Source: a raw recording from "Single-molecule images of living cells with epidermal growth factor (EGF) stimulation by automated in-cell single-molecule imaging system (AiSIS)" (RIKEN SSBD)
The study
A microscope automatically finds, focuses and images living, serum-starved CHO-K1 (Chinese hamster ovary) cells expressing human EGF receptor fused to GFP, while a robot adds EGF or mock solution. The collection has one short movie per well from the inner 60 wells of a 96-well plate, apparently imaged in sequence on one day; 33 are available. Wells are not known to be replicates.

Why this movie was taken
It is one field, from well G9, of that plate survey. Grey is EGFR-GFP in the basal plasma membrane, seen by TIRF with 488 nm light; a spot can be one receptor, a cluster or unresolved neighbours. EGF dose or mock, and time since addition, are unknown; no addition is recorded during the movie. It has 100 consecutive frames, 33 ms apart (3.3 s), 37 µm across (0.072 µm per pixel). Frames were scaled to 8 bits, lightly smoothed and shown at one fixed contrast, without time binning or photobleaching correction. Brightest spots may be clipped; brightness cannot be compared between movies.

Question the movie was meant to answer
How are EGFR-GFP spots distributed on the basal membrane, and how do their number, brightness and position behave over 3.3 s?

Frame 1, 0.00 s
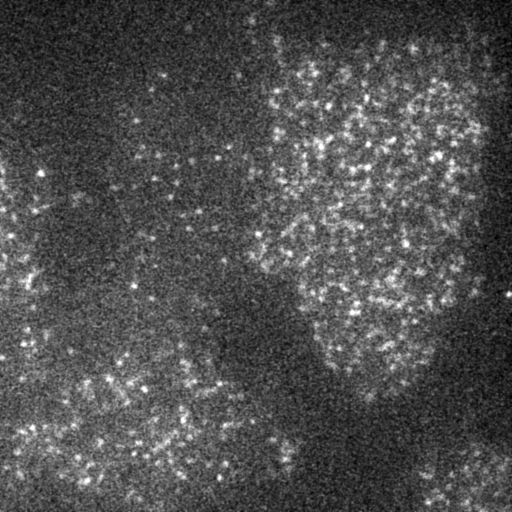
The EGF receptor sits in the plasma membrane of these CHO-K1 cells as a mobile single-pass protein. From other work, CHO-K1 cells have little or no EGFR of their own, so the human EGFR-GFP is probably most of what they carry. EGF binding favours receptor dimers and larger clusters, whose kinases phosphorylate each other's tails, recruit adaptors such as Grb2 and lead to clathrin-mediated uptake. Receptors in pairs or clusters should look brighter and move more slowly, which is what 3.3 s of spot tracking can probe.

At this moment several cells press their basal membranes against the glass, and they differ in how many separate receptor spots they show. One cell is so crowded, with about 0.9 resolvable spots per square micrometre, that many merge over a diffuse haze. The neighbour below and to its left shows fewer, about 0.5 to 0.6, yet its haze is just as strong, so it need not carry fewer receptors; more of them may lie unresolved or slightly farther from the glass. Between them, a dim area with about 0.2 spots per square micrometre is probably a low-expressing cell or loosely attached membrane, since TIRF reports only receptors close to the glass. The unequal spot brightness fits a mix of single receptors, clusters and chance overlaps. Some spots line up in short rows, perhaps along membrane folds or by chance. One frame cannot show whether EGF is bound or how the receptors move.

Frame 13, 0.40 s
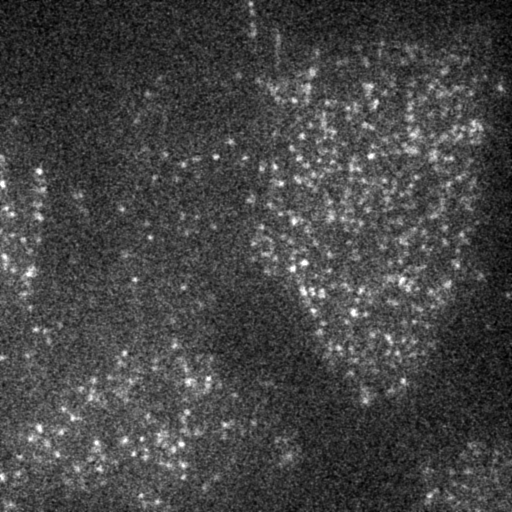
EGF receptors are moving through an otherwise steady basal membrane: the cell outlines hold, while the spot pattern inside the crowded cell is largely reshuffled within 0.4 s. Lateral diffusion is the likely main cause, though in such dense membrane GFP blinking and spots crossing also rearrange the pattern, so few receptors can be followed with confidence. Mobility looks uneven. In the sparse membrane to its left, a few spots stay within a few tenths of a micrometre, perhaps clustered, confined or held in clathrin-coated pits, while others move or vanish.

The crowded cell's haze and many of its spots dim. GFP photobleaching under TIRF light is the likeliest reason, since uptake usually takes tens of seconds or longer.

The rows noted earlier seem to have two origins: those inside the crowded cell dissolve, suggesting chance alignments, but receptors keep marking thin strands above its upper left edge, probably filopodia or retraction fibres. None of this reveals whether EGF is bound.

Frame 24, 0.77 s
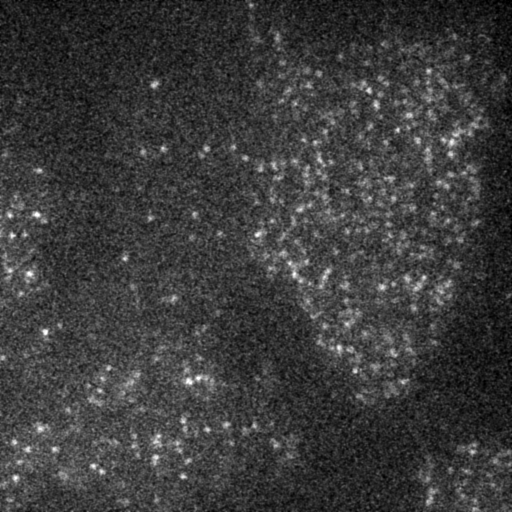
EGF receptors keep mixing within stable cell footprints, and the sparse membrane again shows uneven mobility. In the lower-left cell and the one at the far left, a few bright spots hold within about 0.2 µm while many neighbours move or disappear. These are probably clustered, corralled or pit-bound receptors, though staying put does not by itself mean EGF is bound.

In the dim area, receptors still lie along one line leading to the crowded cell's left edge, although most spots along it have changed position. That favours a thin protrusion, fold or cell border along which receptors move, rather than chance alignment. A spot farther up brightens by 0.70 s near weaker earlier signal; receptors meeting, GFP fluctuation or membrane nearing the glass could each explain it.

The crowded cell dims further without losing its outline, again fitting photobleaching better than retraction. Dense spots there still cannot be linked reliably enough to call any meeting a dimer.

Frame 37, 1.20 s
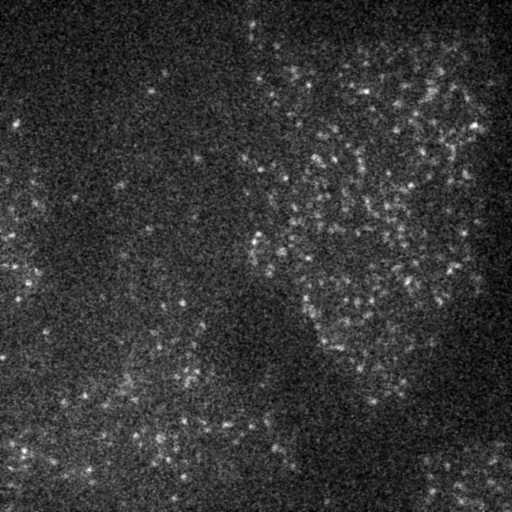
Visible EGF receptors are thinning out in the crowded cell, so individual spots now stand apart from a weaker haze. About a quarter of its spots are lost between 0.77 and 1.20 s while those remaining keep their usual brightness, as expected if GFPs photobleach one by one; the outline still holds. A patch near its centre is thinning fastest: it began with as many spots as its surroundings but shows only about half as many through this interval. A permanently raised patch would have been dim from the start, so the membrane may have lifted there, or lost receptors are refilled slowly, or it may be chance.

Some receptors here are also held: a spot at the upper right edge stays within about 0.2 µm from 0.90 s, and a small group keeps its place at the left edge throughout. They are probably clustered or corralled.

In the far-left membrane, a bright, stationary spot drops sharply between 0.90 and 1.00 s, leaving weak signal in place. That suggests several GFPs, with some bleaching or a partner leaving.

The line of receptors in the dim area has thinned, but so have the spots around it, so this says little against a thin protrusion or fold. At its end beside the crowded cell, one receptor still stays within about 0.1 µm. The strand above the crowded cell still carries receptors.

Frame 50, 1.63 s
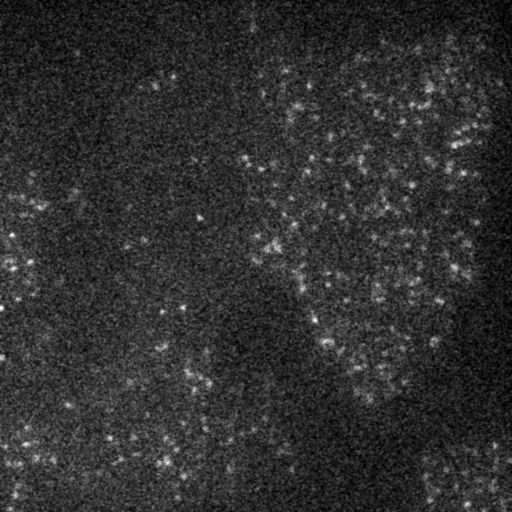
EGF receptors in the crowded cell keep diffusing past a minority that stay put, and one held spot now changes brightness. Near the middle of its right half, this spot stays within about 0.2 µm throughout, brightens gradually to a peak at 1.57 to 1.60 s, then loses about a third of its brightness within one frame at 1.63 s. Receptors briefly joining a confined one would fit, but so would GFP blinking or unresolved overlap; the drop need not be dissociation.

In the far-left area, an isolated bright spot holds until 1.33 s and is gone by 1.50 s, probably by bleaching or blinking, with escape from the evanescent field also possible. At the crowded cell's upper right edge, the held spot fades in place to less than half its brightness by 1.53 s without moving off, so its GFPs probably bleached and confinement there need not have ended. Another spot about 2 µm away holds from 1.40 s.

The spot-poor central patch persists and is now the emptiest part of the interior, which makes chance less likely. Because it held as many receptors as its surroundings at 0.00 s, membrane lifting away or slow refilling after bleaching fits better than a fixed receptor-poor region. Receptors still line the lower left edge, perhaps along a fold or a closely attached margin.

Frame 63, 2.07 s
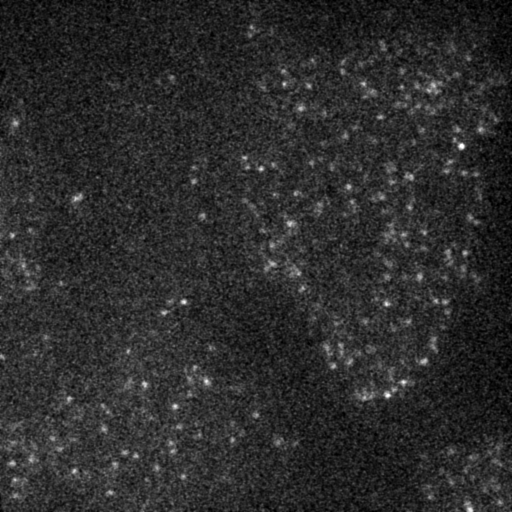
EGF receptors now gather at the crowded cell's lower tip while its interior keeps fading. Between about 1.8 and 2.07 s the tip margin gains signal, and its visible spots rise to about twice the number seen around 1.5 s. Bleaching cannot do that: either unbleached receptors diffuse in, perhaps from upper membrane outside the evanescent field, or the margin settles closer to the glass. By 1.93 s receptors outline the tip.

Elsewhere they keep shuffling, with a few confined in both dense and sparse membrane. One spot in the upper middle of this cell stays within about 0.1 µm throughout, and a pair in the dim area stays within about 0.4 µm. Clustering, cytoskeletal corrals or clathrin-coated pits could hold them.

Holding sites can also lose or gain signal quickly. A fixed spot on the lower left margin lasts until about 1.87 s, then fades by 2.00 s, probably by bleaching or blinking. Near the upper right edge, a weak spot at 2.00 s brightens sharply in place by 2.07 s. That is fast enough for GFP blinking or a chance overlap, so it need not be a dimer forming.

The central patch is now almost empty of spots, again as expected if bleached receptors there are replaced slowly or the membrane has lifted.

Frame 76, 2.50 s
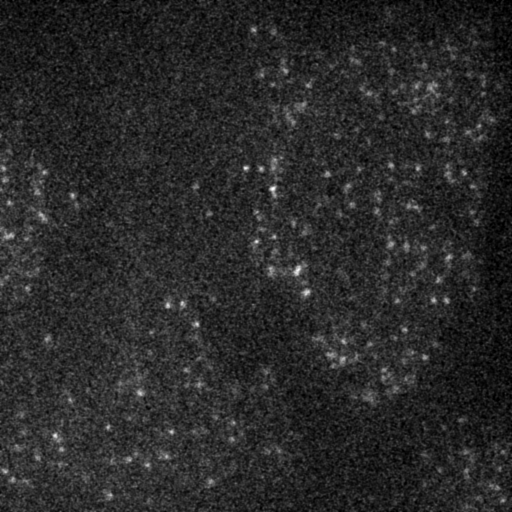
EGF receptors keep reshuffling in the crowded cell, but brighter signal now gathers along its left margin. From about 2.3 s, a receptor row 2.5 to 3 µm long builds up and persists there, and two bright spots farther down the lower left margin stay within a few tenths of a micrometre. Receptors may be slowed at a fold, adhesion or clathrin-coated site, although membrane nearing the glass or chance overlap could also brighten them; nothing here shows active recruitment.

Another spot just outside the new row holds within about 0.1 µm throughout, a clearer case of confinement. At the upper right, a receptor-rich patch persists while its individual spots change, suggesting that membrane shape or local organisation outlasts each receptor's stay.

The spot that flared at 2.07 s near the upper right edge drops back within one frame, and a spot of ordinary brightness stays within about 0.3 µm of the site until about 2.27 s. So the flare lasted only about 0.1 s, favouring blinking or overlap over a stable dimer. The bright outline at the lower tip loses about a quarter of its signal from its peak, yet the tip margin stays clearly brighter than the cell's fading interior. The central patch stays spot-poor.

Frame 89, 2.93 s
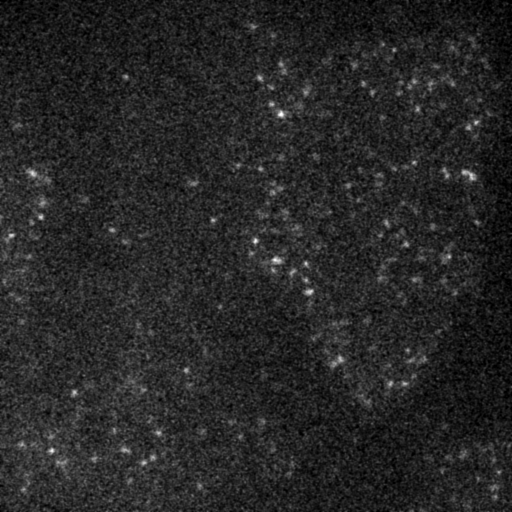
EGF receptors in the crowded cell keep rearranging, while the interior now holds fewer visible spots per area than the outer micrometre or two, the reverse of the start. The receptor just outside the left margin row stays within about 0.1 µm throughout and shows no lasting fall in brightness, although the field around it keeps bleaching; exchange of receptors at one site, or a lucky long-lived cluster, could do that. A lower left margin spot holds within about 0.3 µm while its brightness varies. Local clustering, adhesions or clathrin-coated sites could hold them; edge geometry could add to their brightness.

The margin row fades gradually from about 2.5 s, its upper part first, and has nearly gone by 2.93 s, so that enrichment was temporary. At the upper left, a spot sharpens by 2.80 s and then stays put. A right-edge group ends as a bright close pair, which could be receptors meeting or chance overlap.

In the dim area, both receptors of the held pair are clear until about 2.67 s; one remains bright at 2.77 s, and neither is seen at 2.80 s. Separate bleaching or blinking fits better than joint uptake.

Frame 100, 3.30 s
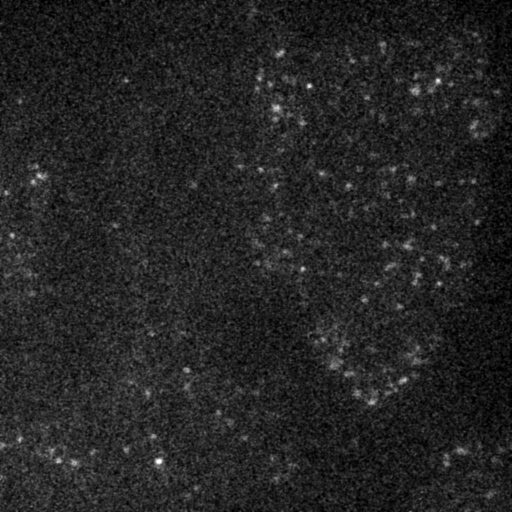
EGF receptors finish the movie still exchanging rapidly within nearly unchanged cell outlines, with a few held. In the crowded cell, a spot right of centre and another on the left margin each stay within about 0.1 µm throughout, so confinement occurs in the interior as well as at the edge. Local clustering, corrals or pits could hold them.

The lower left margin loses its bright group between 3.17 and 3.30 s, and the right-edge pair weakens by 3.13 s. Bleaching could end a dimer's signal as easily as separation, so the pair's nature stays open. The lower tip stands out ever more: its margin has kept about 70% of its starting signal and nearly all its visible spots, while the interior has kept only about a fifth to a third of its signal. The right margin, by contrast, has faded about as much as the interior, so this is not true of every edge. Fresh receptors entering the tip, or membrane lying closer to the glass there, would explain it.

In the lower-left cell, a spot already present at 3.00 s brightens at 3.17 s to become the field's brightest and shifts about 0.4 µm by 3.30 s; a mobile cluster, overlap or GFP fluctuation could explain it. Neither confinement nor brightness reveals whether EGF is bound.

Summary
EGF receptors diffuse in the plasma membrane, and partners, the cytoskeleton or coated pits can slow them. EGF binding favours dimers and clusters that signal and are later internalised. Here the cells keep their outlines for 3.3 s while most receptors rearrange within them. At 0.00 s one cell is so crowded that its spots merge over a haze; its lower-left neighbour shows fewer separate spots over an equally strong haze. The crowded pattern is largely reshuffled by 0.40 s, and by 3.30 s that cell keeps about a quarter of its signal. GFP photobleaching is the likeliest cause: spot number falls more than spot brightness, spots stay equally sharp, and coated pits elsewhere last about a minute (PMC2731173).

The loss is uneven. The interior empties, most of all a central patch that began as full as its surroundings, while the lower tip dims until about 1.5 s, regains signal and spots by about 2.1 s, and stays bright to the end. A row on the left margin builds from 2.3 s and is nearly gone by 2.93 s. A minority of receptors stay put, a few for the whole movie. No EGF response can be identified.

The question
The movie answers this partly. Spots are dense in one cell (about 0.9 per square micrometre at 0.00 s) and sparser in others. In the crowded cell, resolvable spots fall from about 260 to 100 between 0.00 and 3.30 s, mostly as expected from bleaching, while the typical spot dims by only about a quarter, so receptor loss cannot be measured. Some spots drop or flare within about 0.1 s, which does not establish changes in receptor number. Spots that could be linked move about 0.35 µm in 0.33 s (root mean square), while about a quarter of those outside the crowded cell move less than 0.1 µm; the fastest receptors are missed. Crowding prevents reliable tracking early on. Dimerisation, EGF binding and dose effects are not answered.

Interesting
First, some sites hold signal in place with no fall in brightness, including one just outside the crowded cell's left margin from about 0.2 to 3.30 s, although the field around it bleaches. Receptors may exchange at a coated pit, adhesion or cluster, or the site may carry an unusually stable fluorophore. In other cells EGFR pauses in coated pits for about a second even without ligand (PMC4648588). Confinement is fairly certain, its cause is not. Imaging EGFR with clathrin and paxillin markers would separate these.

Second, the crowded cell's lower tip roughly doubles its visible spots between about 1.5 and 2.1 s and ends with about 70% of its starting signal, while the interior falls to about a fifth to a third. Unbleached receptors may enter from upper membrane outside the evanescent field, or the margin may settle closer to the glass. The pattern is fairly sure, replenishment is a guess. Bleaching the basal membrane and following recovery from the edge, alongside a membrane dye, would test it.

Third, the lower-left cell has as strong a haze as the crowded cell but fewer spots, and its signal fades more slowly. More of its receptors may lie unresolved or farther from the glass, so spot density alone may misjudge expression, which could shift ligand-free dimerisation. The difference is clear, its cause untested. Sparse labelling with a membrane-height marker, across expression levels and with and without EGF, would show it.

